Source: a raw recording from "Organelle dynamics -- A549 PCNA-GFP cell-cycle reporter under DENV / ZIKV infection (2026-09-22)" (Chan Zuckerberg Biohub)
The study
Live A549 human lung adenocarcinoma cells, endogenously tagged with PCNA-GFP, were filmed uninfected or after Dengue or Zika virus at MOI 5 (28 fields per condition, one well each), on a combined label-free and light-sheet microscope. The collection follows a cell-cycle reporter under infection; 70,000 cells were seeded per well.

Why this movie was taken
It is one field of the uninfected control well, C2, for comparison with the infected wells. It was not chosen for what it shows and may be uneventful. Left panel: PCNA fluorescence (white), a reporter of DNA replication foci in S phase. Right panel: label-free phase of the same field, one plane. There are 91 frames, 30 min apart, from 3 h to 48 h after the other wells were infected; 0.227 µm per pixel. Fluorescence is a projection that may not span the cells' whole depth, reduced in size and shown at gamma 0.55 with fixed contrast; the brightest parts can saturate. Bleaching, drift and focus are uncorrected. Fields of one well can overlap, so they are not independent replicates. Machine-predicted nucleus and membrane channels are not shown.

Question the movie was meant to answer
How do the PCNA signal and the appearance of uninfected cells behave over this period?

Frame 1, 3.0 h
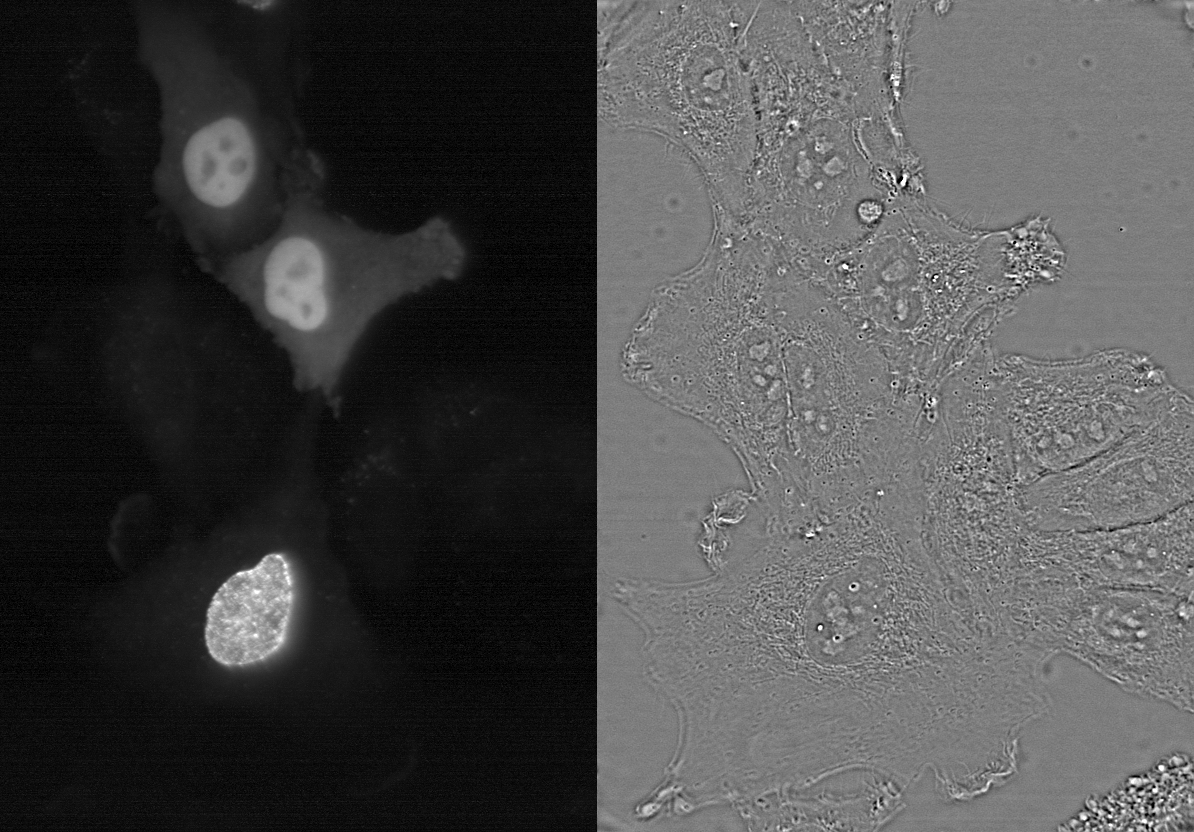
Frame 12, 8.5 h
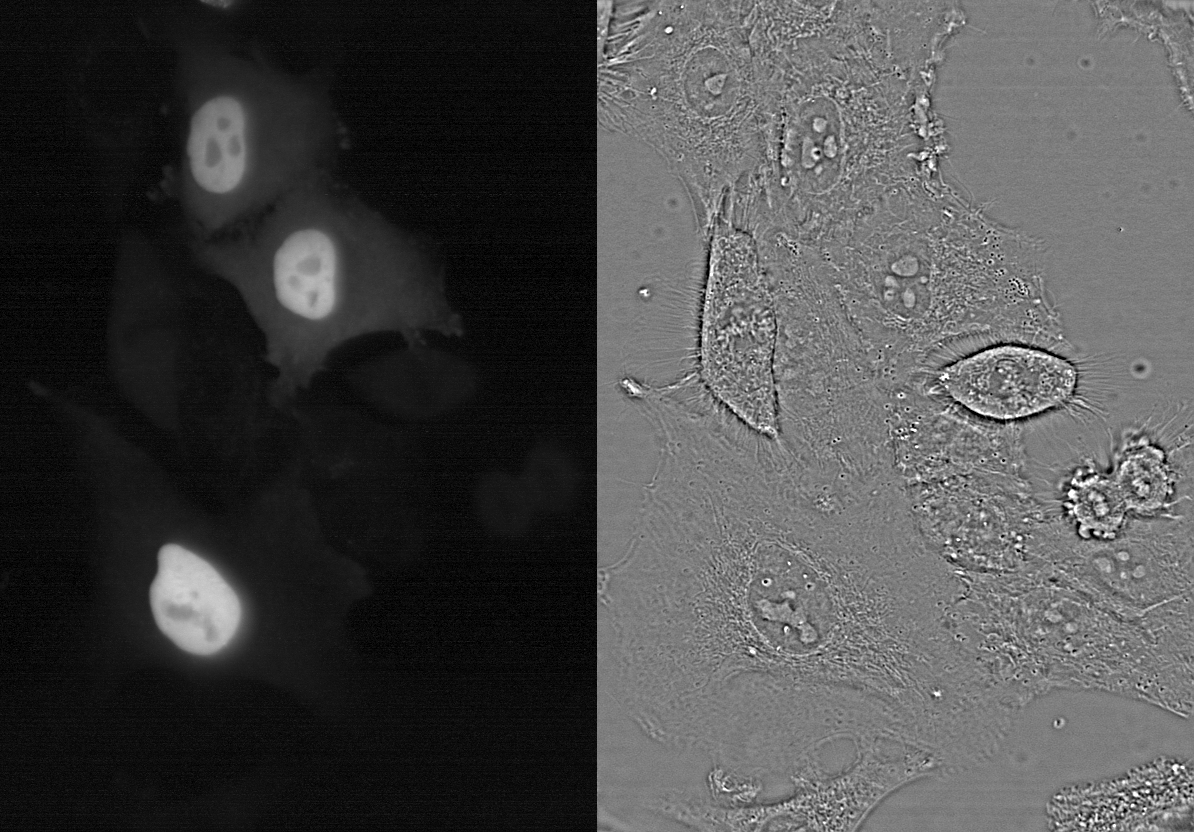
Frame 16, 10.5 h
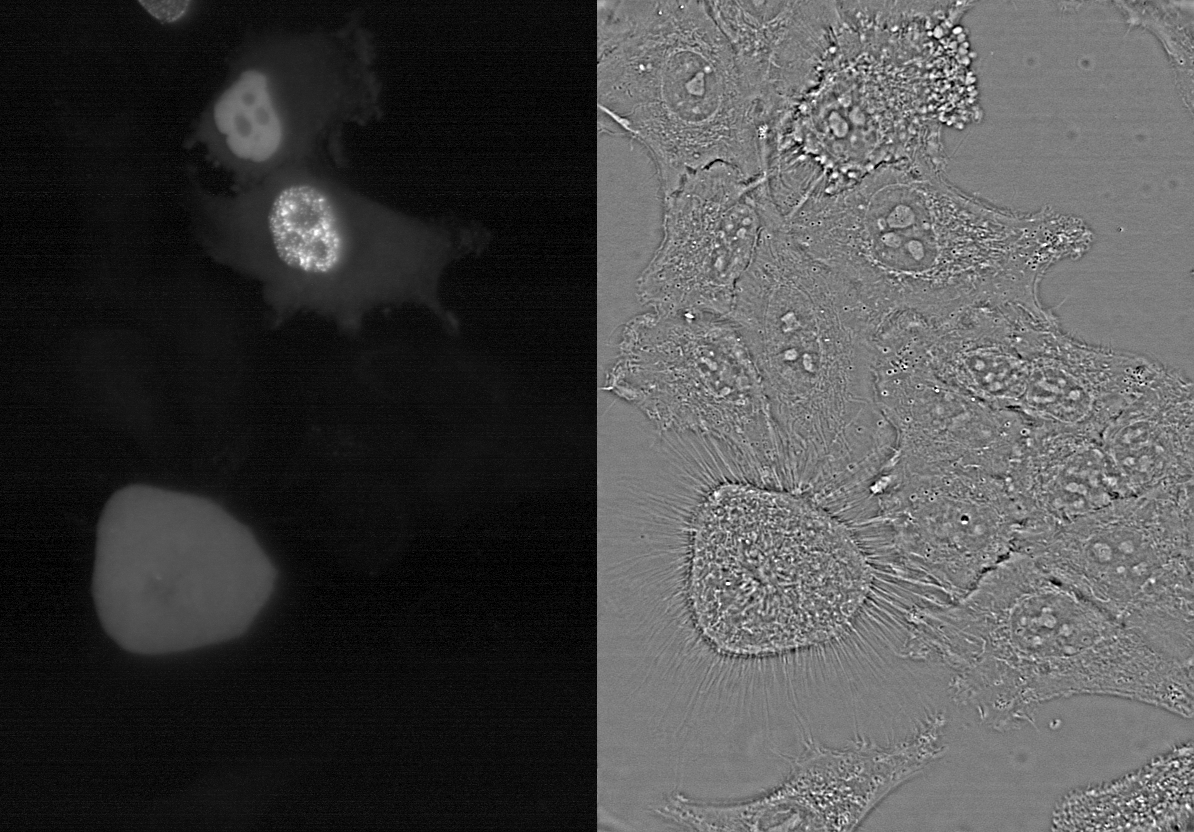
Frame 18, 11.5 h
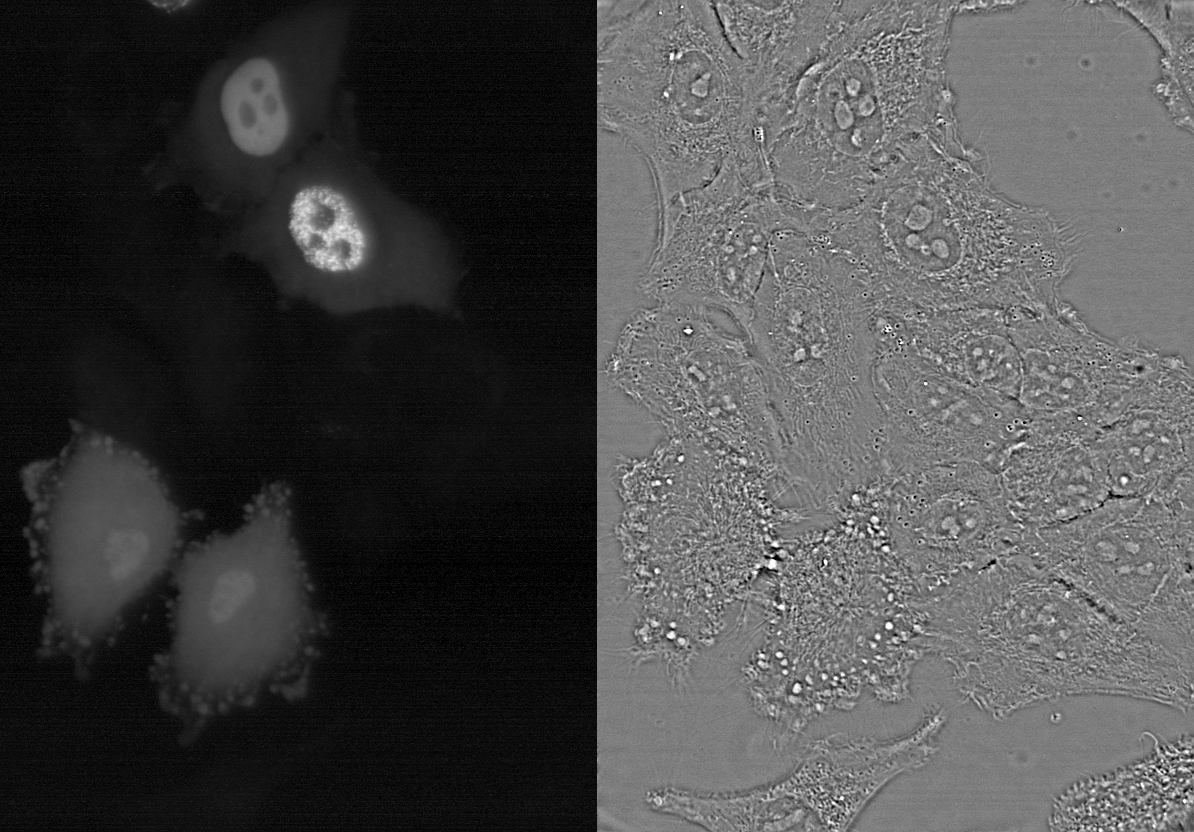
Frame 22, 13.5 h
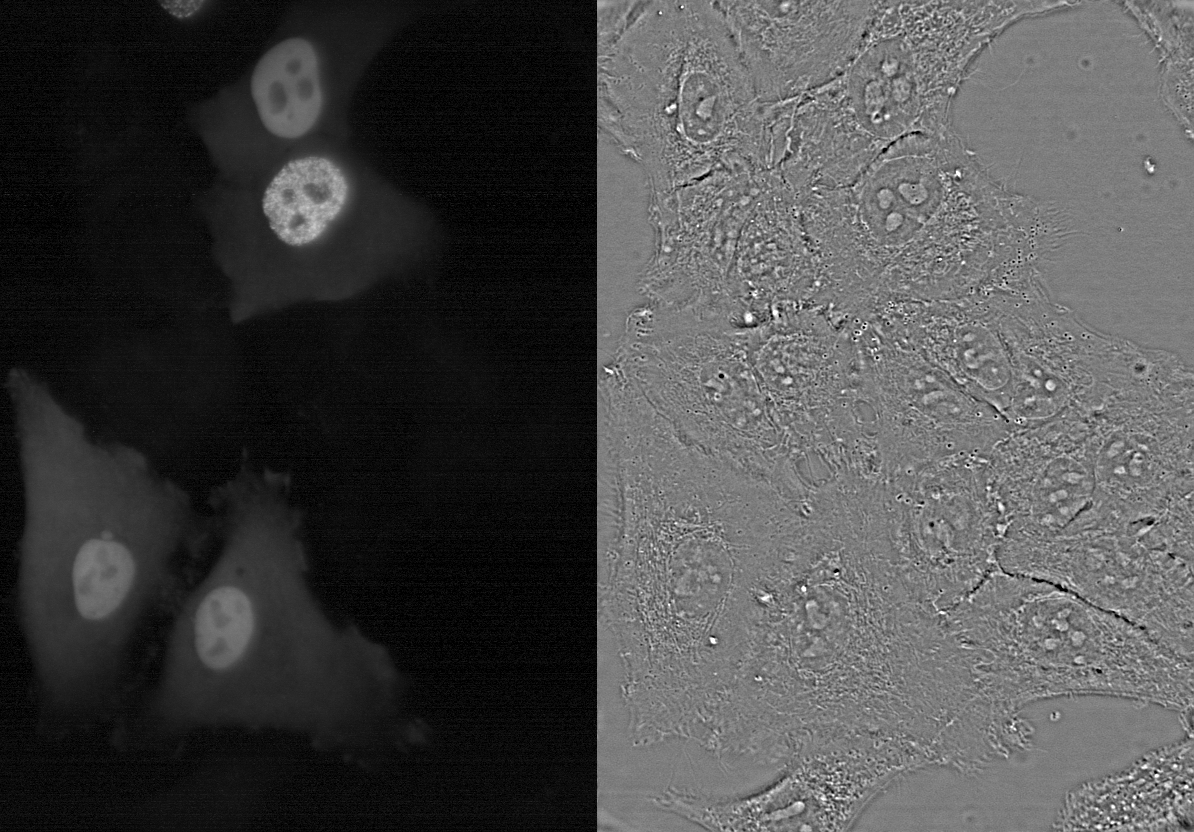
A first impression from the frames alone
Smooth G1 and smooth G2 nuclei look separable by how much PCNA remains in the cytoplasm. Seen: after S (lower cell at 8–9 h, middle cell at 26–27 h, lower daughters at 33.5–36 h) the nucleus is bright and the cytoplasm almost empty. Before S (lower daughters at 13–18 h, granddaughters at 39–45 h, and the two upper cells from 3 h, later shown to be in G1) the nucleus is dimmer and the cytoplasm clearly fluorescent. The cytoplasm darkens around S entry. Established: both stages have mostly unloaded PCNA, so loading at forks cannot explain the difference. Inference: import or retention may rise at S entry and persist through G2, giving a simple stage discriminator that would have classed the uppermost cell as G1 early.

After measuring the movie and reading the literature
Cytoplasmic PCNA only partly separates G1 from G2
In uninfected A549 cells the share of the replication protein PCNA left outside the nucleus was lower after DNA replication than just before it in 9 of 12 cells followed, so it helps to tell G1 from G2, but the two stages overlap.

The cause is untested: there is no raw stack, no independent uninfected well, no DNA or CDK sensor and no way to distinguish moved from newly made PCNA. What can be said is about ratios in one well.

A smooth PCNA nucleus can be in G1 or G2. The first reader saw that G1-like ones sit in a fluorescent cytoplasm and G2-like ones in a nearly dark one. In the main movie this is clear: the middle cell's cytoplasm/nucleus ratio falls from 0.17 to 0.04 and the two daughters' from about 0.4 at birth to 0.02-0.05 in late S. Among 29 pre-S and 28 post-S nuclei in five fields the medians are 0.18 and 0.07.

As a discriminator it is imperfect. The fall holds in 9 of 12 cells followed through S, and in one field in only 1 of 3. Accuracy on held-out fields is 84% with a near ring but 68% with a far one, and nuclear area or total does about as well (AUC 0.93). The uppermost main cell, offered as the test case, read 0.078 shortly before S, a G2-like value, although it was cut by the frame edge. Overlap, which the first reader said would refute the idea, is therefore present.

The timing also differs from the proposal. The ratio falls from division onward in both daughters followed. Across 27 S entries the fall is not significantly steeper than before (17 of 27, p=0.11), and the cytoplasm itself dims in only 15 of 27; the nucleus brightens in 25. After S the ratio rises slightly in 31 of 35 cases, so it does not simply persist; fork release or approaching mitosis could cause that.

Mitotic spreading followed by return to the nucleus and further accumulation fits best. Before S, cytoplasmic loss matched nuclear gain in 2 of 3 cells balanced and covered about 45% in the third; all three gained total signal in S. The projection could distort this: light is lost while cells are round (2.7M and 1.7M at frames 16-17). But one lineage sums to about 4M both before division, when PCNA is nuclear, and in the flat daughters, when it is mostly cytoplasmic, so a purely optical effect is unlikely.

No paper accompanies the data. PMC5464964 reports the nuclear rise and PMC4440926 states the return to the nucleus in G1. What remains is the single-cell ratio through the cycle and its limited use as a stage marker: a modest extension of known behaviour.

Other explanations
(a) Projection or thickness: one lineage (1 of 1 summed) gives 3.5-4.6M before division, with PCNA almost all nuclear, and 3.7-4.3M in the flattened daughters, with PCNA mostly cytoplasmic. This argues against a mainly optical effect. Against that, frames 16-17 around division drop to 2.7M and 1.7M, so the projection misses light from rounded cells, and ring values still depend on local thickness. About 15% as the main cause.
(b) Fork loading alone: post-S nuclei without foci still have lower ratios than pre-S ones in 9 of 12, which loading does not explain; the rise after S suggests it may contribute within S. About 10% as sole cause.
(c) Halo, neighbours and background: halo raises the near ratio of bright G2 nuclei and so works against the difference. Neighbours and background (field medians 5.8-8.9) distort crowded fields; result depends on ring (accuracy 84% near, 68% far). About 10%.
(d) Nuclear growth: area about 4000 to 5700 px from pre-S to post-S. A larger nucleus would hold more; not separated from active import. About 20% as a large contributor.
(e) Balanced degradation outside and synthesis inside the nucleus: not excluded without a photoconvertible tag. About 10%; the net gain in S shows synthesis is part of the picture.

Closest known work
Nearest opened: PMC5464964 (Zerjatke 2017). Endogenous mRuby-PCNA: nuclear level low for 8-10 h after mitosis, then rising to about 2-fold; used to assign phases; redistribution to the cytoplasm at envelope breakdown. Same: reporter principle, nuclear rise, use as stage classifier. Different: passages read measure nuclear PCNA only; supplement not read.
PMC4440926 (zebrafish PCNA chromobody, opened): says PCNA is actively transported back into the nucleus during G1 after division. This already covers the post-mitotic return.
PMC11311332 (HeLa, opened): mean PCNA rises from early G1 to about 2 h into S, then more slowly, with a G2 plateau.
PMC4448323 (opened): phases from nuclear PCNA pattern; G1 and G2 both even.
PMC3447815 and PMC12316910: abstracts only.
Left as new: a cytoplasm/nucleus ratio followed through G1, S and G2 in single cells, and its limited power to separate G1 from G2. I did not find it plotted in the passages read.

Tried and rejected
First pooled analysis (frame-median background, edge cells and mis-tracked nuclei kept): near-ring AUC 0.85, far-ring 0.80. Capped background and edge exclusion gave 0.88 and 0.82; chosen after seeing the first result.
General S-entry switch: not supported (17 of 27, p=0.11). Cytoplasmic darkening at entry: only 15 of 27. Persistence through G2: not supported (ratio rises in 31 of 35).
My earlier draft said the effect repeats in 4 of 4 fields and that totals barely change in the main daughters; the per-field pairs and the S-phase totals do not support those wordings and both are narrowed here.
Dengue C3_0130: no pair. Nine literature searches, titles and abstracts only, found no plot of the ratio by phase.

